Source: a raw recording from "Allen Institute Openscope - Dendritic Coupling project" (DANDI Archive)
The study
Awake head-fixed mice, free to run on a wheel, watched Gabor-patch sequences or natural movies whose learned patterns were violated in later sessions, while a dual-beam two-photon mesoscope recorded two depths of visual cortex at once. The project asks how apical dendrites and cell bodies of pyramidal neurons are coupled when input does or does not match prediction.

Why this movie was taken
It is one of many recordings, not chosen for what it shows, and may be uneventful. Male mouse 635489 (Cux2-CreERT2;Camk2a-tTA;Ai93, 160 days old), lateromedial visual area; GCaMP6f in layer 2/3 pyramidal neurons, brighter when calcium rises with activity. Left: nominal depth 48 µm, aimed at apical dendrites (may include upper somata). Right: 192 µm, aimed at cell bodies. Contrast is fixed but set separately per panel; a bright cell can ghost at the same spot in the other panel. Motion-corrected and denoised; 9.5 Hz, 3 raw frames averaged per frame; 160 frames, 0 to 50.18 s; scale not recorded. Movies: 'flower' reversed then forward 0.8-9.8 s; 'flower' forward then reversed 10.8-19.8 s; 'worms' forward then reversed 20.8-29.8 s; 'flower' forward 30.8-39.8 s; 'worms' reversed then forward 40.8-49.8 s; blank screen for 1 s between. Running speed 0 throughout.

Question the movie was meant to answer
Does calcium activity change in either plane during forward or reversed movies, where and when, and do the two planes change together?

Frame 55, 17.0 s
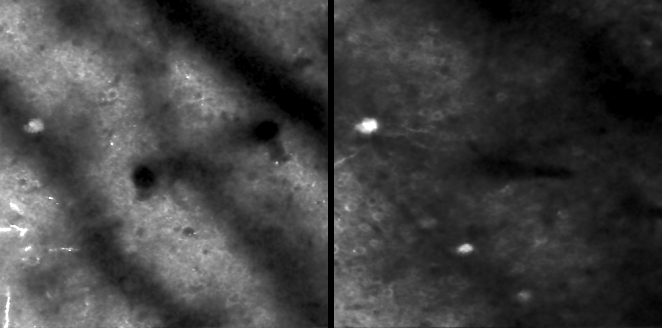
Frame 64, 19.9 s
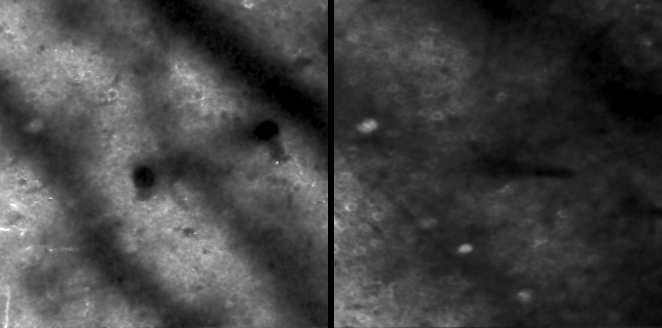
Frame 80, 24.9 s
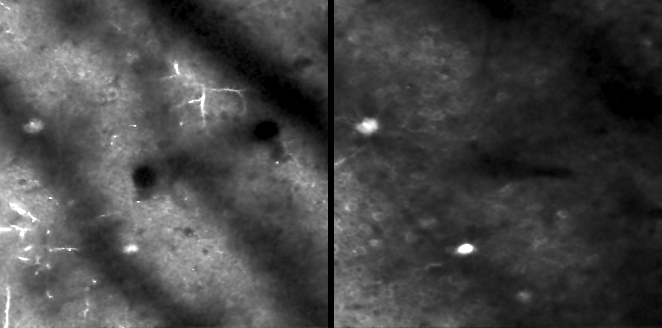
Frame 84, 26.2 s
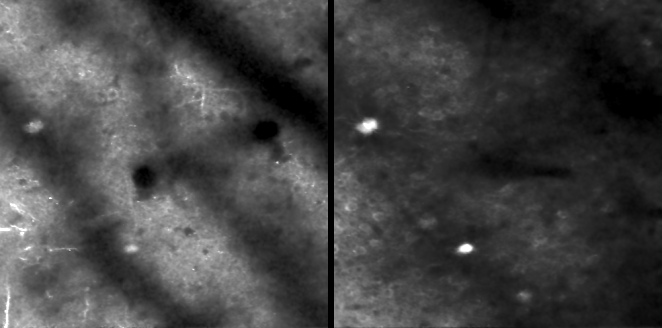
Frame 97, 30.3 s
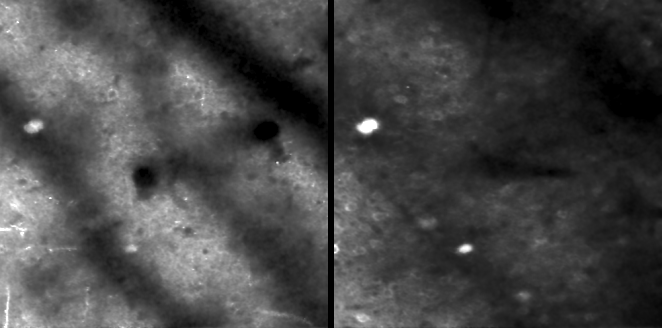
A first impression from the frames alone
One shallow punctum follows the pair at every surge, even when other shallow members drop out. The punctum rises with the pair in each burst, including 41.7 and 49.2 s without a strong edge flare. The summary's change correlation is 0.79 here and 0.75 a day earlier, with little change beneath it. It clears before the somata, as a thin process might. It is the strongest available candidate for a tuft fragment of a pair cell, although a shared presynaptic input or an axonal element remains possible.

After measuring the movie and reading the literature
One shallow speck tracks one deep cell
A tiny bright speck near the brain surface brightened with all five main surges of one particular deeper nerve cell, and did so again less regularly at the same spot a day earlier, so it may be part of that cell, although the recording cannot trace any connection.

The parent of this speck cannot be traced in these data, and on one clear occasion it failed to follow its supposed cell. What is seen is narrower than the first reader wrote.

In the shallow plane a spot two or three pixels across brightens with 5 of 5 threshold surges of deep cell A, and all 5 of its own events coincide with A. A stricter threshold gives 3 of 4. It does not follow the pair: with A removed its link to cell B is 0.06, against 0.74 for A with B removed, and it is silent at the one B-only event. At 41.7 s it surges with A while B and the edge neurite do not. Dropping any one event leaves 0.70-0.76.

The spot is present a day earlier, again A-specific (0.73). Regularity is poorer there: automatic detection finds it at 2 of 4 A surges; by hand it rises at 7 of 8 and misses 28.8 s, where A rises 1076 units and the spot 14, although at 12.6 s it rises 380 with only 458 in A. The planes shifted differently between days, and the spot moved with the shallow tissue, so it is not a deep ghost.

It is A's best shallow match outside its ghost on both days (0.74, 0.72), but a denser shift test puts the field-wide null at 0.49 and 0.52, so the margin is smaller than I first reported. B and another deep cell, C, have comparable matches.

Could processing have made it? Averaging three frames limits timing to 0.32 s, and denoising may smear onsets; I make no timing claim. Display clipping flattens A at its peaks and the spot slightly, so 'clears first' is not supported. Denoising or projection would not readily make one spot follow one distant cell at a tissue-registered place on two days. The clips are single 50 s excerpts of about 65 minutes, so event counts may not be typical.

I judge it a thin process of A (about 60%), inferred. A separate co-driven neuron or axon is the main rival (about 32%). Tuft, spine and bouton are not distinguished, and the cause of the miss is untested. The claim covers one spot and one cell in one mouse.

The nearest opened paper, PMC6821494, already shows L2/3 dendritic calcium mostly coincident with somatic events, and allows local modulation; PMC8979587 offers a mechanism for misses. What remains new is one untraced LM example repeated across two days.

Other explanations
1. Process of another neuron or axon co-driven with A, including a presynaptic input: about 32%. For: the miss, the uneven ratios, the early climb, and B and C also having matches. Against: best shallow match to A on 2 of 2 days, under different stimuli.

2. Tuft fragment of cell B: under 3%. Partial -0.09 to 0.06; silent at the B-only event.

3. Crosstalk ghost: under 3%. P moved with the shallow plane. Against this dismissal: the pixel below correlates on the previous day (0.48), but at about a fifth of the amplitude.

4. Focus, motion or denoising artefact: under 3%. No repeated frames; fixed-position shift null 0.29.

5. Member of the edge-neurite ensemble: under 3%. Edge neurite flat at 41.7 s while P rises; unrelated the previous day (0.02, -0.05).

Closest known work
Nearest: PMC6821494 (opened, passages): simultaneous soma and dendrite/spine GCaMP6f imaging in L2/3; most dendritic transients coincide with global events, independent ones are rare, local amplitude modulation is allowed. Same: soma-locked small structures with variable gain. Differs: sparse label with imaged morphology, motor cortex. Left as new: only one untraced candidate pair in LM, repeated on two days.

PMC8979587 (opened, passages): back-propagating spikes fail to raise calcium in some L2/3 branches; a possible mechanism for the miss, untested here.

PMC6974354 (opened, passages): high soma-tuft coupling in V1 layer 5, about 40% of events lost toward the distal tuft. Differs: layer 5, known same cell.

PMC12121936 (opened, passages): groups axon or dendrite ROIs of one neuron by activity correlation. Differs: no soma match.

PMC10192216 (opened, passages): predecessor data; suggests conservative merging of ROIs with correlation above 0.8.

PMC10860604 (opened, passages): predecessor analysis; no same-neuron recording.

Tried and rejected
Crosstalk: rejected by between-day plane shifts. Pair membership: rejected by partials and one B-only event. Two-cell mixture in A's bilobed outline: previous-day event images before A saturates have the same shape (r 0.93-0.98), including the missed event. Faster clearance of P: inconsistent. Stable lead of P: half-rise differences from the ghost run +0.01 to -0.62 s, most near or under one 0.32 s frame; no claim. Other A-followers: (111,143) not confirmed a day earlier (-0.12), (57,203) weak (0.27). Base rate: with 29 shifts, A clears its whole-field null by 0.25 in the main movie and 0.20 the previous day; of the 56 listed cells (14 in each of four movies) only three clear it by more than 0.2 (A and B main, C previous day), none in AM or the other mouse, where bright matches came mostly from few-event cells. Earlier five-shift nulls were too low, and my 'about double' is withdrawn.

